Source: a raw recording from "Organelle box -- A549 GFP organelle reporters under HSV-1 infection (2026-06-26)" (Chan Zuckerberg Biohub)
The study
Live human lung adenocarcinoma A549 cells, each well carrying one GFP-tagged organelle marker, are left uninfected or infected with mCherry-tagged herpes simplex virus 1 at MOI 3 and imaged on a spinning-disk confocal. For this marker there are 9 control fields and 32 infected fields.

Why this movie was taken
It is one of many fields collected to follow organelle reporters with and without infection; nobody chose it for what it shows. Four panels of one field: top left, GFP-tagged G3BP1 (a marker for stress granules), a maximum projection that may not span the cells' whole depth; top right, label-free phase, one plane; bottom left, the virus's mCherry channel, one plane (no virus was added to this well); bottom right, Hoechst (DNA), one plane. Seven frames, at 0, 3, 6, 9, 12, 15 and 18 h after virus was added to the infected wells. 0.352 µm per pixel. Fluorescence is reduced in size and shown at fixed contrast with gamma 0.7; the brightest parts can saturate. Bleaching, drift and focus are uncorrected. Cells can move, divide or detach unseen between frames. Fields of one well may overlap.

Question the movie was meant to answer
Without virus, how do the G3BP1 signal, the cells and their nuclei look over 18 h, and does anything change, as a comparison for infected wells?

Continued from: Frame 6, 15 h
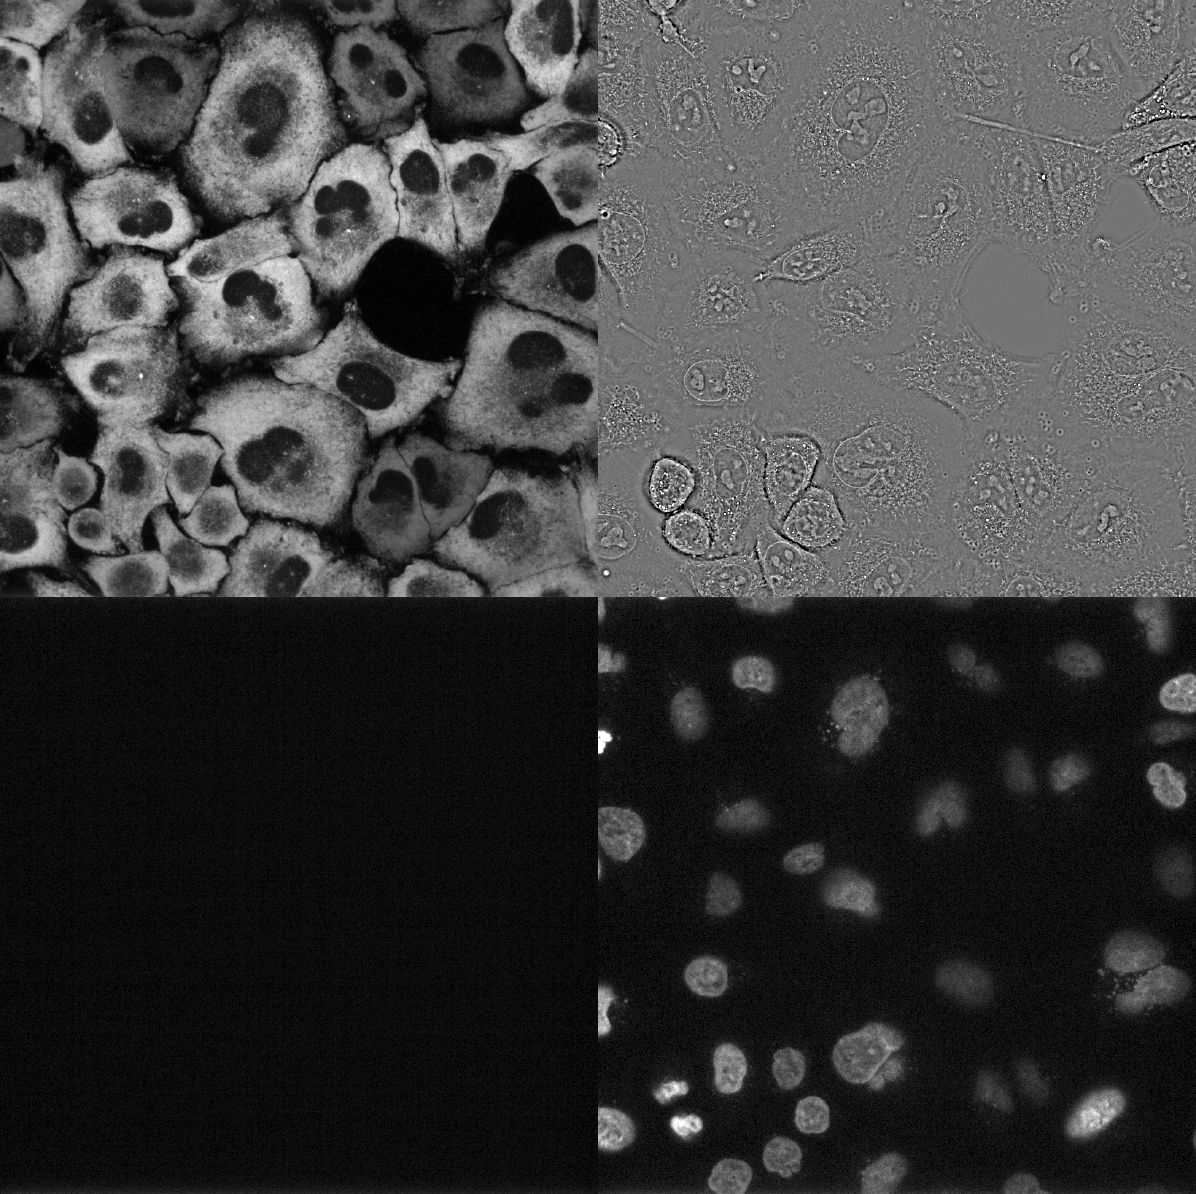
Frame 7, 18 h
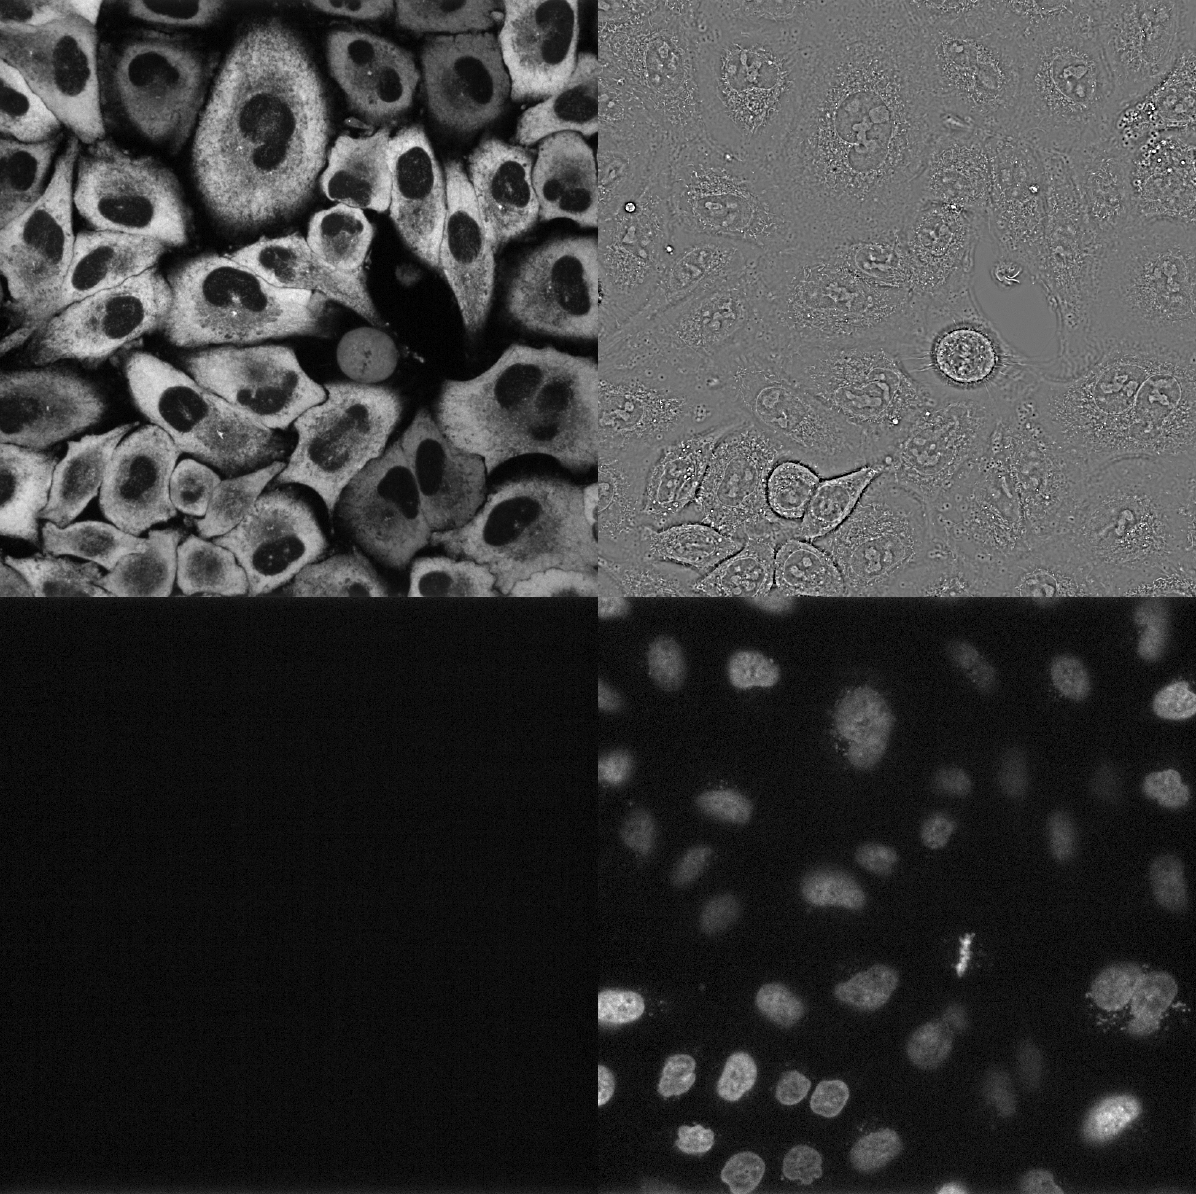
The virus-free population is still dividing at 18 h. A cell beside the gap is in metaphase, its chromosomes in a thin edge-on plate and retraction fibres radiating from its round body. It is probably the smooth-nucleated cell that lined the gap at 15 h, and its rounding would help explain why the gap has reopened and lengthened. Its G3BP1 is diffuse and dimmer than in spread neighbours.

Two irregular cells have probably divided unseen. Two smaller cells at similar reporter level now occupy the place of the large cell with a lobed nucleus and satellites; their nuclei, about 270 and 280 µm², together match its 535 µm², and one again has a small satellite, so satellite nuclei neither block division nor end with it. The three-lobed cell above the gap is likewise replaced by two compact cells with crescent-shaped nuclei, neither showing its bright focus. Mitosis may clear or dilute such foci, although the mid-field cell keeps its own. The lower-left telophase pair has spread and decondensed most of its chromatin. The dim pair stays dim, supporting low reporter content.

The granular cells at the right edge keep droplets they have carried since 0 h, with intact nuclei, so this is no new damage. No widespread granule response appears.

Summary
These virus-free A549 cells kept growing and dividing for 18 h without a widespread stress-granule response. G3BP1 condenses with mRNA released when translation initiation stalls; here it stayed dispersed through the cytoplasm and out of most interphase nuclei, consistent with continued translation, which was not measured. Many cells held one or a few small foci, often juxtanuclear, in every frame.

Between 0 and 3 h, two touching cells at the right became one multinucleate cytoplasm, still single at 18 h. A new pair at upper left was in late telophase or just past it at 6 h. Three dim cells along the upper edge apparently divided unseen between 6 and 9 h. Another cell was in mitosis at 9 h, three were in metaphase at 12 h and had apparently divided by 15 h, and a lower-left pair was finishing division at 15 h. By 18 h a large cell with satellite nuclei and a three-lobed cell had probably divided, and one cell was in metaphase. Mitotic G3BP1 stayed diffuse and dimmed, then recovered in the daughters of the 12 h plates. Several daughters soon had notched or lobed nuclei. Division, spreading and migration filled most of the gaps, though the central gap reopened as its neighbour rounded.

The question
The movie answers this clearly for this field, but only partly as a general baseline. Without virus, G3BP1 remains mostly diffuse in all seven frames and mCherry stays empty. What changes is the population: it becomes denser, from roughly 27 to 40 detectable nuclei, with divisions in or between most frames after 3 h. Rounding, lobed nuclei and multinucleation therefore also occur without infection, so none alone identifies HSV-1 effects. Granule pattern is more informative: here no more than about nine foci lay within 20 µm of one another, and a second control field looked the same, whereas two infected fields had cells with dozens of scattered puncta. The reporter can therefore form many puncta, though without a stressor control or a second marker these cannot be called stress granules. Three-hour sampling could miss transient granules, and uncorrected bleaching and focus, with changing cell thickness, limit intensity comparisons.

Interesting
1. The right-hand pair merged within 3 h and did not divide in any sampled frame. Failed cytokinesis or fusion could explain it, and either could yield a polyploid cell. I am fairly sure of the merger, not its cause. Imaging every few minutes with a membrane marker, plus mixing two differently labelled populations, would separate them.

2. The mid-field cell kept its juxtanuclear G3BP1 foci to 18 h, while the three-lobed cell's focus was absent after its probable division. Such foci may be long-lived accumulations that mitosis clears or dilutes; a daughter of the 6 h division had a focus by 12 h, so any loss may be temporary. Persistence is fairly likely; clearance is tentative. Staining for eIF3, poly(A) RNA, pericentrin and LAMP1, cycloheximide treatment and FRAP would test their identity.

3. Cells with satellite nuclei apparently divide: one at the upper edge by 9 h, one at lower right in metaphase at 12 h with a single plate, and the large one by 18 h, after which one daughter again had a satellite. Mitosis may gather these fragments into the main nuclei or remake them through lagging chromosomes. The divisions are likely, the fate of each fragment unknown; a histone reporter imaged every few minutes would show it. The Hoechst specks around the large upper cell and the multinucleate cell are a separate matter: fainter specks also surround metaphase plates, so they are not confined to non-dividing cells.

